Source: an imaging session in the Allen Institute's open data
# At the front of the wave, but not trained: a motor cortex neuron wired to a water spout

For 17 minutes, one neuron near the top of a mouse's motor cortex controlled a water spout. Its activity pulled the spout toward the mouth, and the mouse earned 44 drops. In other work, neurons given this job typically become more active within minutes. This one did not. It burst about 13 times a minute before the task and about 13 times a minute during it.

The neuron had a place in the circuit all the same. Its bursts marked the front edge of a wave that ran through 14 neighbours around bouts of licking. That wave lasted longer when the mouse licked for longer, and it needed no water. The clearest outside trigger for the neuron was the spout being pulled away after a failed trial, a moment when its activity could not yet move anything. The session shows a group of cells that seem to follow the starting and stopping of the animal's own activity, with the interface riding on a cell at their leading edge.

## The circuit and the task

The upper layers of motor cortex combine sensory input, signals about movement and signals about arousal. A brain–computer interface makes one of their cells, the conditioned neuron, responsible for reward, and so asks whether the brain can find that cell and drive it. In earlier work with this task, the conditioned neuron's response grew 2.2-fold on average within 40 trials while most of its neighbours changed little (Daie and colleagues, 2026, bioRxiv preprint).

Here a nine-month-old, water-restricted male was imaged 120 micrometres deep in primary motor cortex, at about the top of layer 2/3. The cells carried the calcium indicator XCaMP-G. Their type is unknown, because the records name no driver line or virus that would have switched the indicator on. The mouse's earlier training is also unrecorded. The experimenter chose 27 cell-sized regions, which were followed at 58 frames per second during 104 seconds of rest and, 17 minutes later, during 83 trials.

Each trial opened with a tone. The further the conditioned neuron brightened above a fixed threshold, the faster the spout advanced. If it covered 7 mm within 10 seconds, a lick in the next two seconds released water. About three seconds after the trial ended, the spout was withdrawn for the next one.

Signal sizes below are percentages of a cell's baseline fluorescence. A burst is a distinct calcium transient of at least 40%, since single spikes were not resolved. Licks were registered only when the tongue touched the spout, and no record of limbs, whiskers or pupil was available.

## The conditioned neuron did no more than it did at rest

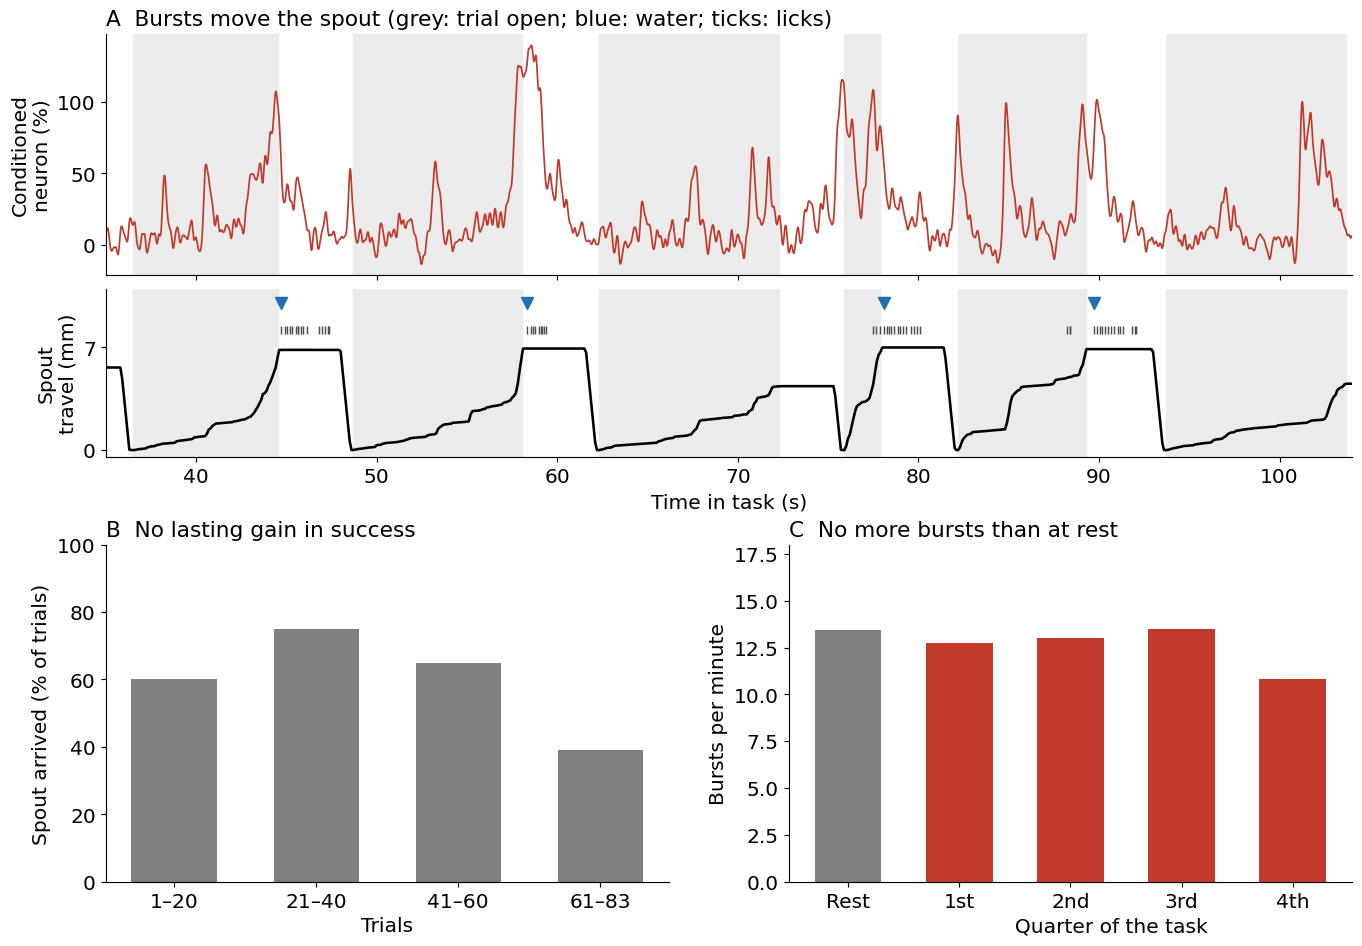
The conditioned neuron fired short, isolated bursts that rose in about 0.1 s and fell by half in about 0.35 s. A typical burst was worth 1.6 mm of travel, so most successes took several bursts or one long one. The spout arrived on 49 of 83 trials, after a median of 6.5 s, and the mouse collected the water on 44.

Success ran at 60%, 75%, 65% and 39% over four successive blocks of about 20 trials. The early rise amounts to three trials, and the neuron shows no matching change. It burst 13.4 times a minute at rest, and 12.8, 13.0, 13.5 and 10.8 times a minute in the four quarters of the task. Its bursts were smaller in the task, with a median peak of 74% against 99% at rest, though a change of focus between the recordings could contribute.

Nor did it concentrate its output where it counted. Fed through an approximate model of the interface, its recorded activity yields 40 arrivals. The same activity slid to random times yields 38, with a chance range of 32 to 45. Its resting activity would have succeeded in 87% of ten-second windows, even allowing for the cell being 8% dimmer during the task. The rest period was short, so that figure is rough.

Some of the spout's travel came from the apparatus. With the neuron at baseline, imaging noise and a small standing command still moved it about 2.6 mm in ten seconds, a fifth of all travel. The command also sometimes froze at a raised level for up to 1.2 s, and such freezes supplied about 15% of all travel, including most of the two fastest arrivals.

Why the neuron was not recruited cannot be settled from one session. A plausible reason is that its ordinary bursts already paid on more than half the trials, while the creep and the freezes blurred the link between a burst and its result.

## It bursts at the front of a wave through 14 neighbours

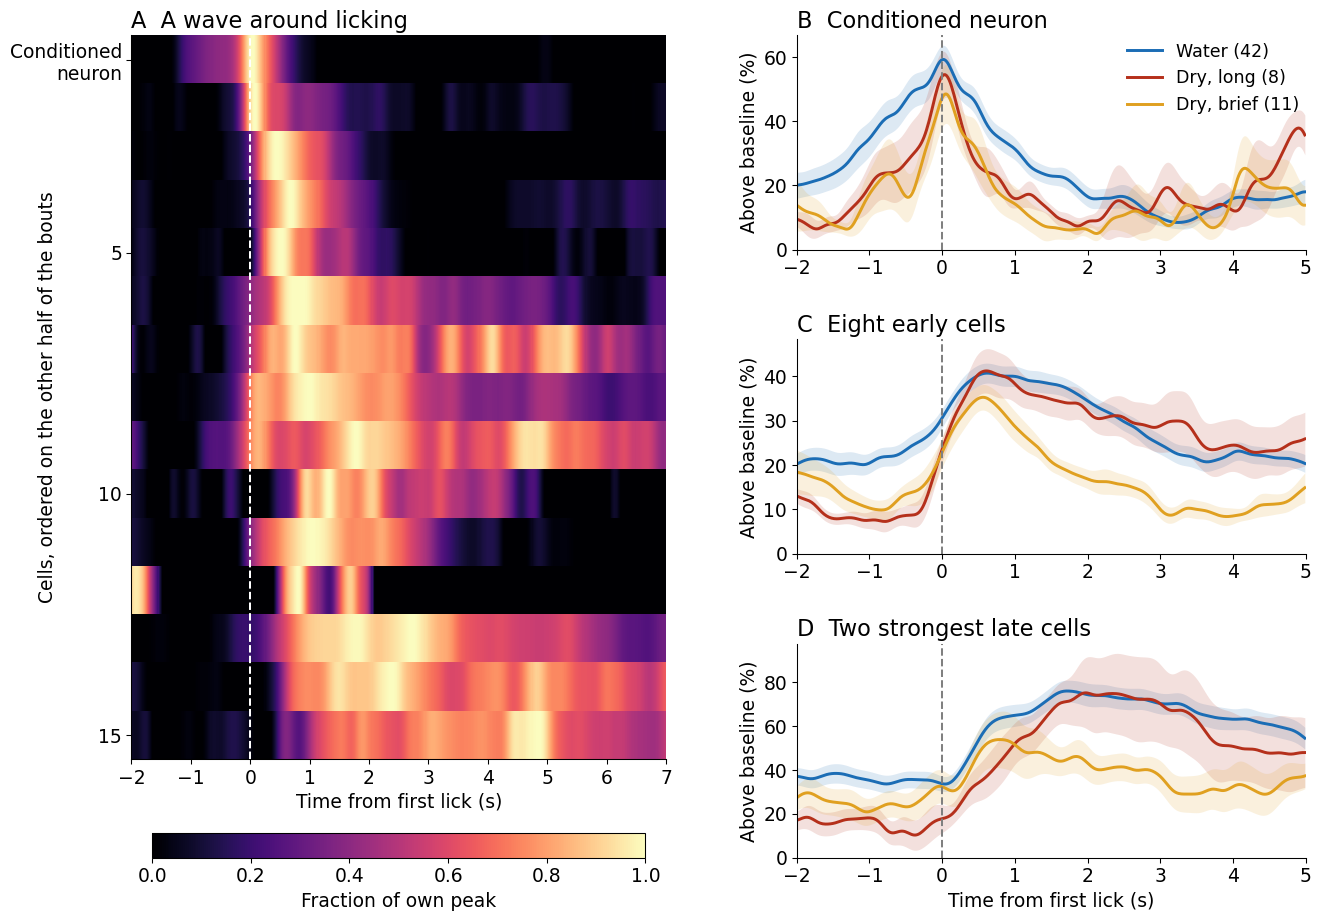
Fourteen other cells rose and fell together. The median correlation between two of them was 0.37 in the task and 0.33 at rest. Pairs that were tightly coupled at rest stayed so in the task (the two patterns, with the conditioned neuron included, correlated at 0.80). The group therefore existed before the day's first trial. Its members were seldom quiet: seven of them spent more than 40% of the task at least 25% above baseline.

Around the 65 bouts of licking, the cells came on in a consistent order. The conditioned neuron reached half its peak 0.5 s before the first lick, peaked at the lick, and was half gone 0.5 s later. Eight early cells peaked between 0.1 and 1.0 s after the lick. Six late cells peaked at 1.6 s or later, and the two strongest of these stayed above half their peak until about 5 s. The order held between alternate bouts (rank correlation 0.88), although one weak late cell barely responded in the held-out half.

Part of the conditioned neuron's lead is built in, because its bursts bring the spout within reach of the tongue. But the front of the wave did not need licking. On 91 bursts that fell well away from any lick, water or withdrawal, the eight most responsive neighbours rose by an average of 14% over the next second. The same eight rose by 6% after bursts at rest, when there was no task at all (p = 0.01). The larger rise in the task could reflect the feel of the moving spout, and need not mean stronger connections.

The tail of the wave was different. The two strongest late cells rose by 34% after bursts that led into licking, but by only 2% after bursts away from it. Over the whole task they were uncorrelated with the conditioned neuron.

The quickest neighbours started at the same moment as the conditioned neuron, and the rest of the eight within 0.2 s. Calcium signals are too slow to tell a synaptic chain from a shared input, but a shared input is likelier, since about a third of these neighbours' sharp rises came without a full burst. The conditioned neuron seems to answer the start of that input and then stop, while the late cells build mainly when licking follows. Differences in how cells clear calcium could add to the spread.

The shared input may accompany a body movement. During the task the image of the brain matched its reference less well whenever the conditioned neuron was active (correlation −0.44, against at most −0.19 for any other region). That link was much weaker with the spout still (−0.16) and at rest (−0.10), so the moving spout may itself be the cause. The bursts are unlikely to be movement artefacts. While the neuron brightened by 55% on average, nine quiet regions each changed by less than 5%. Discounting measured brain motion and the background seen in those regions left the correlation within the group at 0.35.

## The wave follows licking and does not need water

Seen only on successful trials, the late cells look like reward cells. They rise just after the drop and stay up for seconds. The mouse supplied its own control by licking 19 times in bouts that brought no water. These dry bouts were short, a median of 0.7 s against 2.6 s for rewarded ones.

The wave came anyway (panels B to D above). Between one and three seconds after the first lick, the 14 cells had risen by 16% on dry bouts and 15% on rewarded ones. The match is partly a coincidence, because dry bouts began from a quieter state and ended at a lower level, 29% above baseline against 38%.

The length of a dry bout predicted the size of that rise (rank correlation 0.65, p = 0.003). Eleven bouts shorter than a second set off the early cells, but the group was only 6% up one to three seconds later. Eight longer bouts raised it by 27%, to the same level as rewarded ones. The two strongest late cells likewise reached 69% above baseline on long dry bouts and 72% with water, but only 43% on brief ones. One early cell did prefer water, rising by 16% against 1%, though its preference could not be separated from the greater number of licks.

The simplest reading is that the wave reports an attempt to drink, and is sustained by the licking itself or by the arousal that goes with it. Water was not needed for a full wave, although so few long dry bouts cannot exclude a modest extra response to it.

## Taking the spout away excites the neuron, mostly after failure

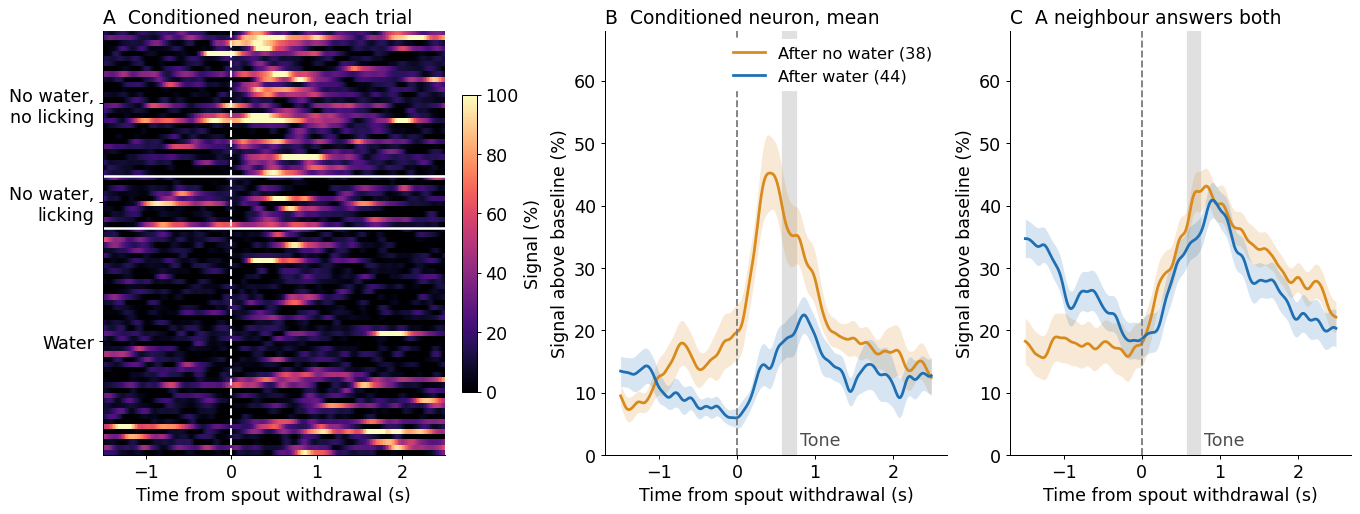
The conditioned neuron responded to the spout's retreat. After the 38 trials that ended without water, it rose by 23%, reaching half its peak in 0.2 s and its peak at 0.4 s. The tone typically came at 0.6 s, so the response was already falling when the trial opened. An average aligned to the tone would have made this look like anticipation of the new trial. Full bursts followed 42% of these withdrawals, against 15% of random moments.

After the 44 rewarded trials, the spout retreated farther, yet the neuron rose by only 8% over the same period (p = 0.004 for the difference), with a small peak later, just after the tone. Following a success the apparatus waited for the neuron to be quiet before withdrawing. But the gap remained among trials on which the neuron started equally quiet, and among trials with a similar interval since its last burst. So neither that rule nor simple fatigue of the cell explains it. Nor had the circuit stopped registering the event, since one neighbour climbed to nearly the same peak after both outcomes.

It is tempting to call this a disappointment signal, but the details argue for caution. On ten trials the mouse had just been licking without getting water, and there the response was 8%, the same as after reward. On the 28 trials with neither water nor recent licking it was 29%, a suggestive difference only (p = 0.08). Across all trials, the more active the 14 neighbours had been in the preceding seconds, the smaller the response (rank correlation −0.34). Water, recent licking and the spout's position were too entangled to separate. With the spout close to the mouth, the difference between outcomes shrank to about half and was no longer reliable.

My guess is that the sound or touch of the retreating spout startles an idle mouse into moving, and that the neuron fires at this change of state. A mouse that has just been licking has less of a change to make. That would fit the cell's place at the front of the wave.

## The group's longest silences come late in the session

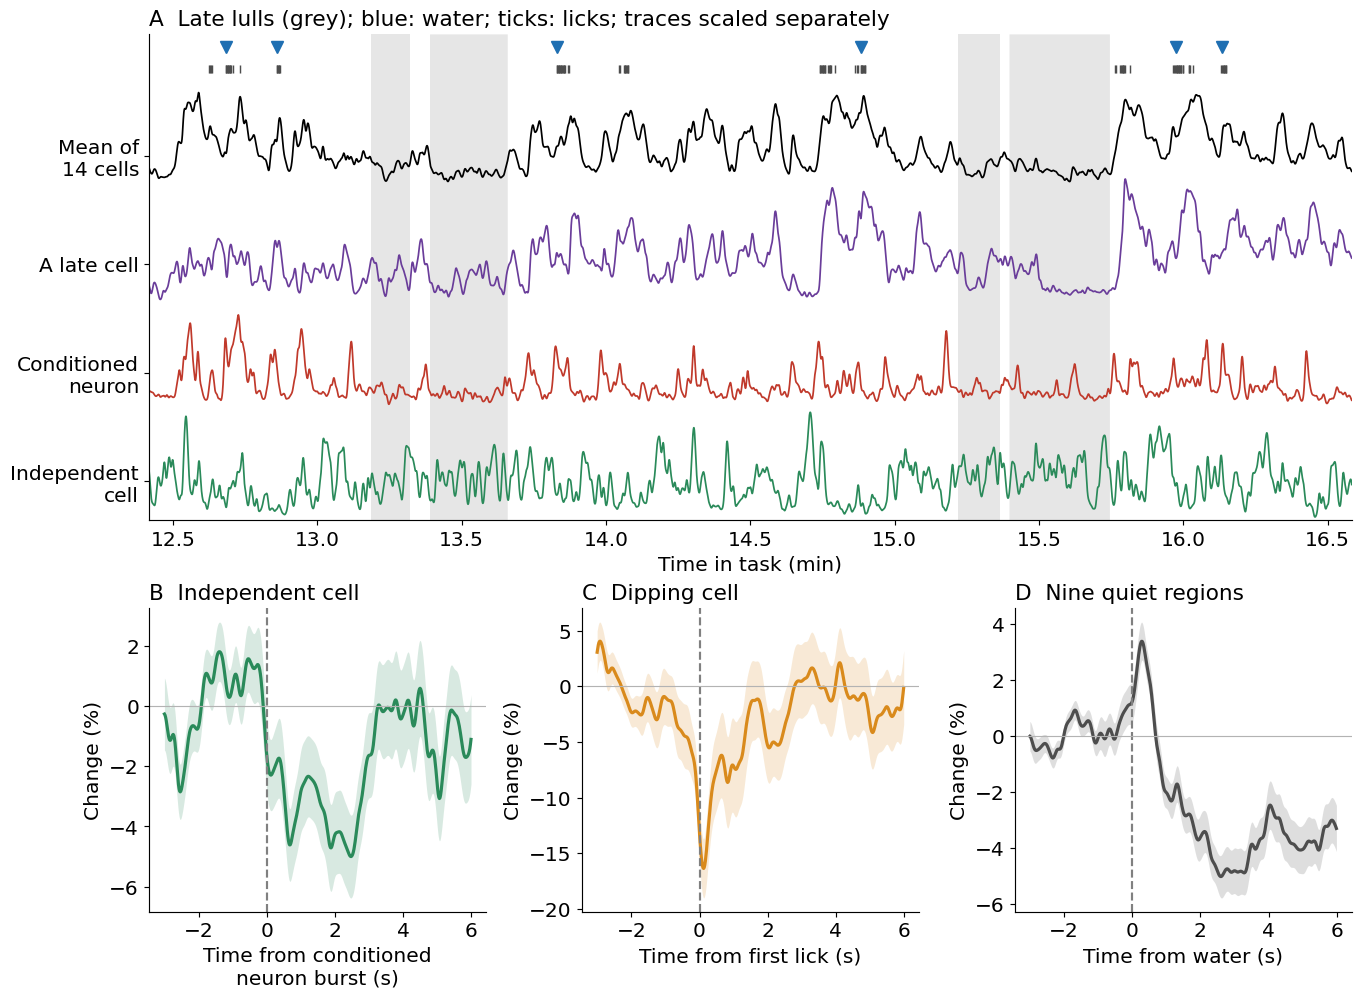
The responses themselves showed no reliable adaptation. Over seconds, the size of a burst did not depend on the time since the previous one (rank correlation 0.02). Between the first 22 rewards and the last 22, the strongest late cell's rise held steady (43% and 46%), while the next strongest went from 32% to 20%, within its variation between trials. The mouse gave about 11 licks per drop in both halves. The withdrawal response after failure fell from 33% in the first half to 17% in the second, but it too varied too much for the trend to be reliable.

The more visible change was in the time between waves. On twelve occasions the 14 cells stayed jointly low for more than six seconds. These lulls filled 9% of the time during the first 66 trials and 25% during the last 17, an excess that comes from just two quiet spells. The two longest lulls, 16 and 21 s, both came in the final four minutes. In the longest, one late cell sank to 57% of its usual brightness and went flat, which shows how much steady activity it carried the rest of the time.

During lulls the conditioned neuron burst 7.4 times a minute, against 13.3 otherwise (p < 0.001), and licking nearly stopped. The spout arrived on only 5 of the last 17 trials, compared with 44 of the first 66. That dividing line was drawn after seeing the data, and the decline across the whole session is only marginal (p = 0.05).

Lapses of arousal or engagement are a plausible cause of the lulls, since the quiet regions barely changed during them. A separate, slower change was probably optical. Over the task the brain drifted a few micrometres sideways, and the quiet regions faded by a median of 15%. The long lulls remain when that fading is allowed for. The conditioned neuron's baseline dimmed by only about 3%, but against a fixed threshold that accounts for roughly 30% of its lost drive to the spout.

## Two cells go the other way, and some dimming is probably optical

One busy cell stood apart from the group (correlation −0.07). It kept producing transients right through the long lulls, when its neighbours were nearly silent. After bursts of the conditioned neuron in the task it dropped by about 4% on average and stayed down for over two seconds. The drop appeared in both halves of the session and was well beyond chance, and the quiet regions showed no such change. This is the best candidate here for a cell that is inhibited when the wave begins, though a loss of excitation would look the same.

A second cell dipped sharply, by about 17%, for 0.6 s around the first lick. It had followed the group's slow swings at rest (correlation 0.66) but hardly did so in the task (0.15). Its dip is less secure as inhibition. The brain shifted slightly in depth at that instant and the quiet regions brightened by 3%, so the cell may have slipped partly out of focus.

The nine quiet regions showed little beyond a slow, shared fluctuation. Five of them dimmed by about 6% between two and four seconds after water, with the low point near 2.7 s. They could be mistaken for cells suppressed by reward. But their brightness tracked the brain's sideways position throughout the task (correlation 0.93), and the brain shifted in the dimming direction while the mouse drank. Measured motion predicts about half of the dip. Widening blood vessels could supply the rest, since they absorb light and alter even activity-independent fluorescence in this kind of imaging (Yogesh and colleagues, 2025, eLife). I would not count these regions as inhibited neurons.

## What kind of circuit this might be

In this one mouse, 14 of 27 hand-picked regions formed a coupled group with a brief front and a long tail, and the conditioned neuron was tied to the front. The group was present at rest, rose with licking whether or not water came, and fell quiet when licking stopped for long stretches. These proportions describe the chosen cells and not the cortex at large.

Shallow cells that are busy, correlated and tied to behavioural state resemble the inhibitory interneurons that express vasoactive intestinal peptide (VIP). Other work shows that VIP cells across the cortex are recruited by both reward and punishment, some rapidly and some with a delay, and that they also follow arousal (Szadai and colleagues, 2022, eLife). They inhibit other interneurons, which would offer an explanation for the independent cell. The resemblance is only a guess, since excitatory cells sharing a movement-related input could behave in much the same way.

Whatever their type, the interface was attached to a cell that seems to mark the start of active episodes. Its bursts were sparse and brief, and trials were won when enough of them happened to fall within ten seconds. Over 83 trials, the rewards that followed did not make them more frequent.

